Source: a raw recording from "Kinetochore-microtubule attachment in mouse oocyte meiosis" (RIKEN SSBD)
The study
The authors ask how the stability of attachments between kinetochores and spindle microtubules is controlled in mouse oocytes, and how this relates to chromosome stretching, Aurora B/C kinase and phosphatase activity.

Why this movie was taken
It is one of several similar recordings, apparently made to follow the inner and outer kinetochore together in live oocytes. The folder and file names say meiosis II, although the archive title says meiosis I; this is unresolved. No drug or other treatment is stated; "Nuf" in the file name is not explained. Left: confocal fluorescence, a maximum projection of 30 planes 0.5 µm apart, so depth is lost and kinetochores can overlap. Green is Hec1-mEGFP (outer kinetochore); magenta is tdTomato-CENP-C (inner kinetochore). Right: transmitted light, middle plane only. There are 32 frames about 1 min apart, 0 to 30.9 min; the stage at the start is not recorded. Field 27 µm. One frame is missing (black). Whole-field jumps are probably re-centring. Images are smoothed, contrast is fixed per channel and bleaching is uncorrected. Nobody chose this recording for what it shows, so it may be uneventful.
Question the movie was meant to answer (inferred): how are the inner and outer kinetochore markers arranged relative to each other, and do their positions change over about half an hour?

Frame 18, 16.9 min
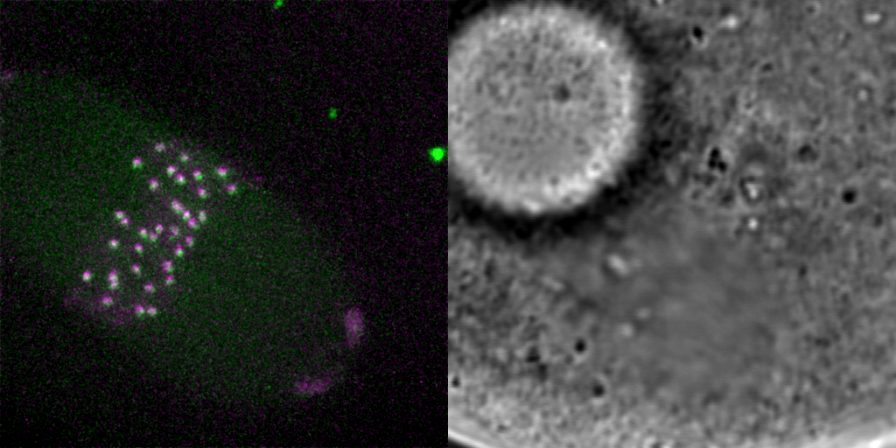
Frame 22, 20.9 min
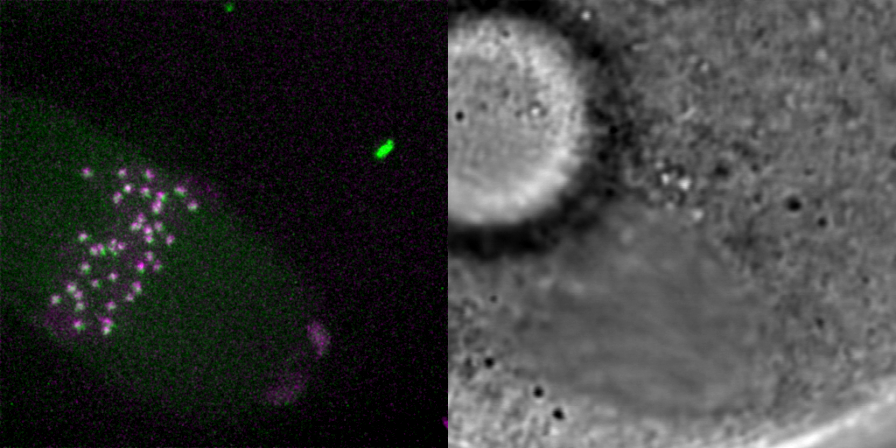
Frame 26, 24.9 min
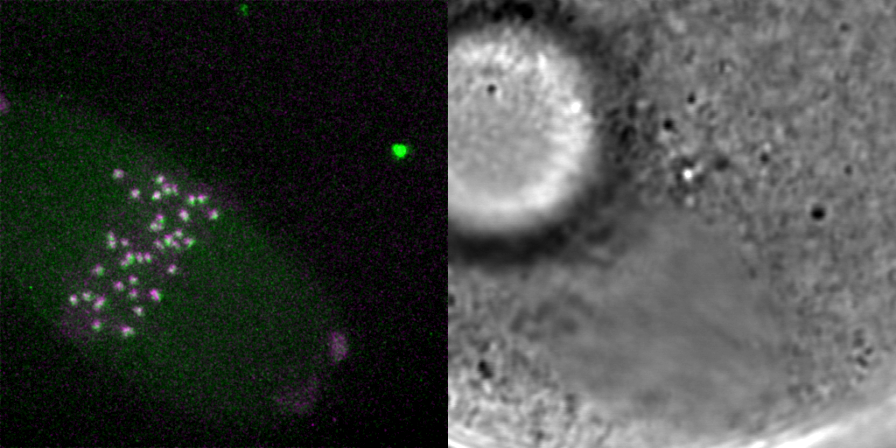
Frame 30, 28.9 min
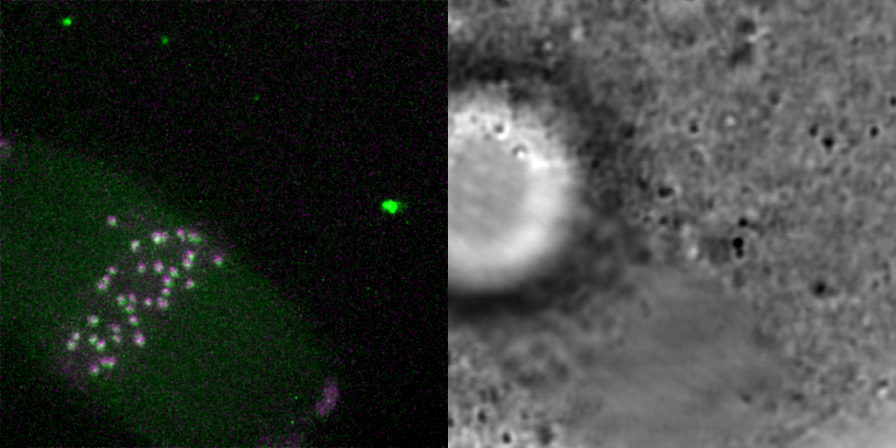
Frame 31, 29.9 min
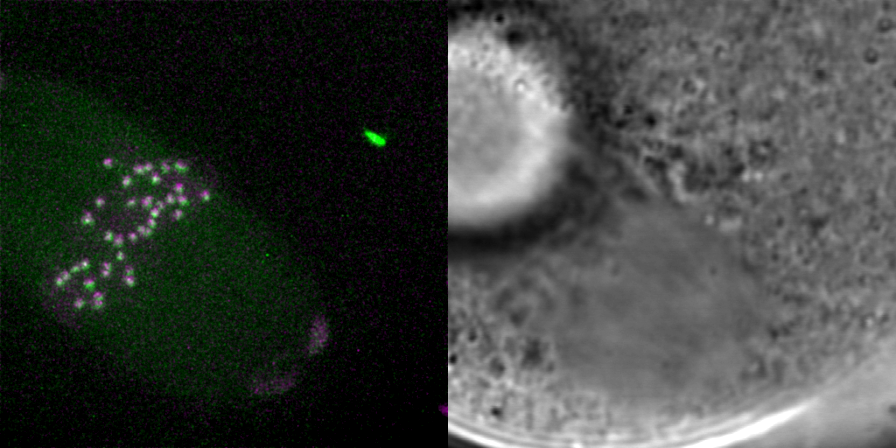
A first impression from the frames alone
A Hec1-only rod tumbles but hardly travels, as if confined. Seen: a bright Hec1-channel body without CENP-C alternates between round and rod outlines and lies at different angles (for example 23.9 and 30.9 min). By eye, its position relative to the band changes by only about 2 to 3 µm over 14 min, mostly as slow approach. An earlier Hec1-only cluster moved about 2 to 3 µm within one minute. Inference: a rigid assembly of expressed Hec1, possibly with Ndc80 partners or on a microtubule fragment, is rotating while trapped in a cytoplasmic mesh or held at one point.

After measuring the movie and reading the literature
A drifting Hec1 rod, not shown to be trapped
In one egg, a bright rod of the tagged kinetochore protein Hec1 drifts at least as far as its slow turning predicts for a free rod in a thick fluid, so this recording gives no sign of tight trapping, although a wide or moving cage cannot be excluded.

Some tests the claim needs could not be run: 3D length, faster frames, motion against nearby granules (tried, registration too poor), and tubulin or Nuf2 labelling. What follows concerns one body in one oocyte.

The body is real. It is present in 15 of 15 usable frames, lacks CENP-C, and changes between near-round (1.0 x 0.9 µm) and rod-like (2.18 x 0.55 µm) outlines at different angles. It ends 2.0 µm from its start against the kinetochores, or 3.2 µm once spindle turning is removed; an earlier, smaller cluster moved 3.0 µm in one minute. The reader's distances hold.

What fails is 'as if confined'. A tightly trapped body stops exploring, so its mean squared displacement flattens. Here it rises to 6.1 µm² at 11 min with exponent 1.27, within the free-walk range of 0.34 to 1.40 and reached by 0 to 3.5% of simulated confined tracks. Without one large step the exponent is 1.01, which still shows no plateau but no longer excludes loose confinement.

Turning gives a second test, since for a free rod turning and travel are linked whatever the viscosity. In the six frame pairs with a clear axis it turned 1 to 42 degrees, median 13: slow turning, not brisk tumbling. A free 1.7 µm rod turning at the best-fitting rate would step 0.36 µm and travel 0.27 to 2.1 µm in 11 min. From frame 21 the body stepped about 0.42 µm and travelled 1.8 µm. It travels no less than expected.

Results against this reading: the body looks short too often for random orientation (0.4 to 5% chance), so it may tilt preferentially, be lobed or change length; the projection and saturation could also contribute. A rod in movie L7 kept its length (1.9 to 2.1 µm) and turned, but moved only 0.33 µm in 5 min, with a flat last point. Six frames cannot tell trapping from chance, but the wide drift is not shown to be general. Bulk transport or spindle motion could also produce the drift.

Hec1-only filaments or rods appear in three of five other movies, as long filaments in two and dense arrays in one. That the body is a piece of such material, and that expressed Hec1 causes it, are inferences.

The nearest paper opened, PMC7054987, reports diffusion of 0.072 µm² per minute for much larger passive droplets in prophase oocytes; here it is 0.07, or 0.034 without the large step. Only the object is new. The source paper was unavailable; the record mentions no such bodies.

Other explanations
1. Caged or held at one point: about 15%. For: the over-frequent round outlines; the exponent from frame 21 (1.01) does not exclude loose confinement; the L7 rod moves little. Against: no plateau, and travel not less than turning predicts. A cage wider than about 3 µm, or one moving with the cytoplasm, is not excluded; both would look like drift in the spindle frame.
2. Directed or bulk transport, or spindle motion past a still body: about 20%. For: exponent 1.27 and mostly one-way movement. Against: within the Brownian range. Motion relative to cytoplasm could not be measured (r 0.08 to 0.31).
3. Real length change, or a flat or lobed bundle instead of a tilting rigid rod: about 15%, compatible with passive motion. For: width 0.55 to 0.96 µm and lobed outlines. Against: 1 of 1 tracked L7 rod keeps 1.9 to 2.1 µm.
4. Composition, Hec1(-Nuf2) self-assembly or Hec1 on a microtubule bundle: undecided. Filaments are much brighter than the spindle, a mild point against coating of ordinary microtubules.
5. Imaging artefact or debris: under 5%; it is found in 15 of 15 frames and shifts with the field.

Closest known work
PMC7054987 (opened at search words), the nearest: passive oil droplets and beads in prophase I mouse oocytes diffuse actively; droplet MSD is linear with D 0.072 µm²/min, and droplets are almost immobile in cytochalasin D. Same: motion without a plateau and a D of the same order (0.07 all frames, 0.034 from frame 21). Differs: droplets of 5 to 30 µm, other stage, no rods or angles; agreement in D across sizes may be chance. Left as new: only the object, a Hec1 rod, and its angles.
PMC7253481, PMC12214816, PMC3659288 and PMC3030568, each opened at search words: Ndc80/Hec1 in mouse oocytes or human cells; the returned passages describe no cytoplasmic Hec1 filaments.
PMC2761730 (abstract opening only): Mps1 and Polo on filaments in hypoxic Drosophila oocytes; other proteins, species and trigger.

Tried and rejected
Transmitted-light registration: false 62 px jump at frame 29, poor local match; not used. Integrated signal as constant mass: saturated. Angles of round frames (18 to 20, 26, 30) and hence the earlier 25 deg median: withdrawn, replaced by clear-axis pairs. Automatic counts in other movies include kinetochores and spindle haze; presence judged by eye.
Could processing have made it? The body itself, no. But the projection hides tilt and depth, so round outlines and apparent length change may come from it; smoothing, gamma and saturation broaden widths; one-minute sampling hides fast motion within a small cage.

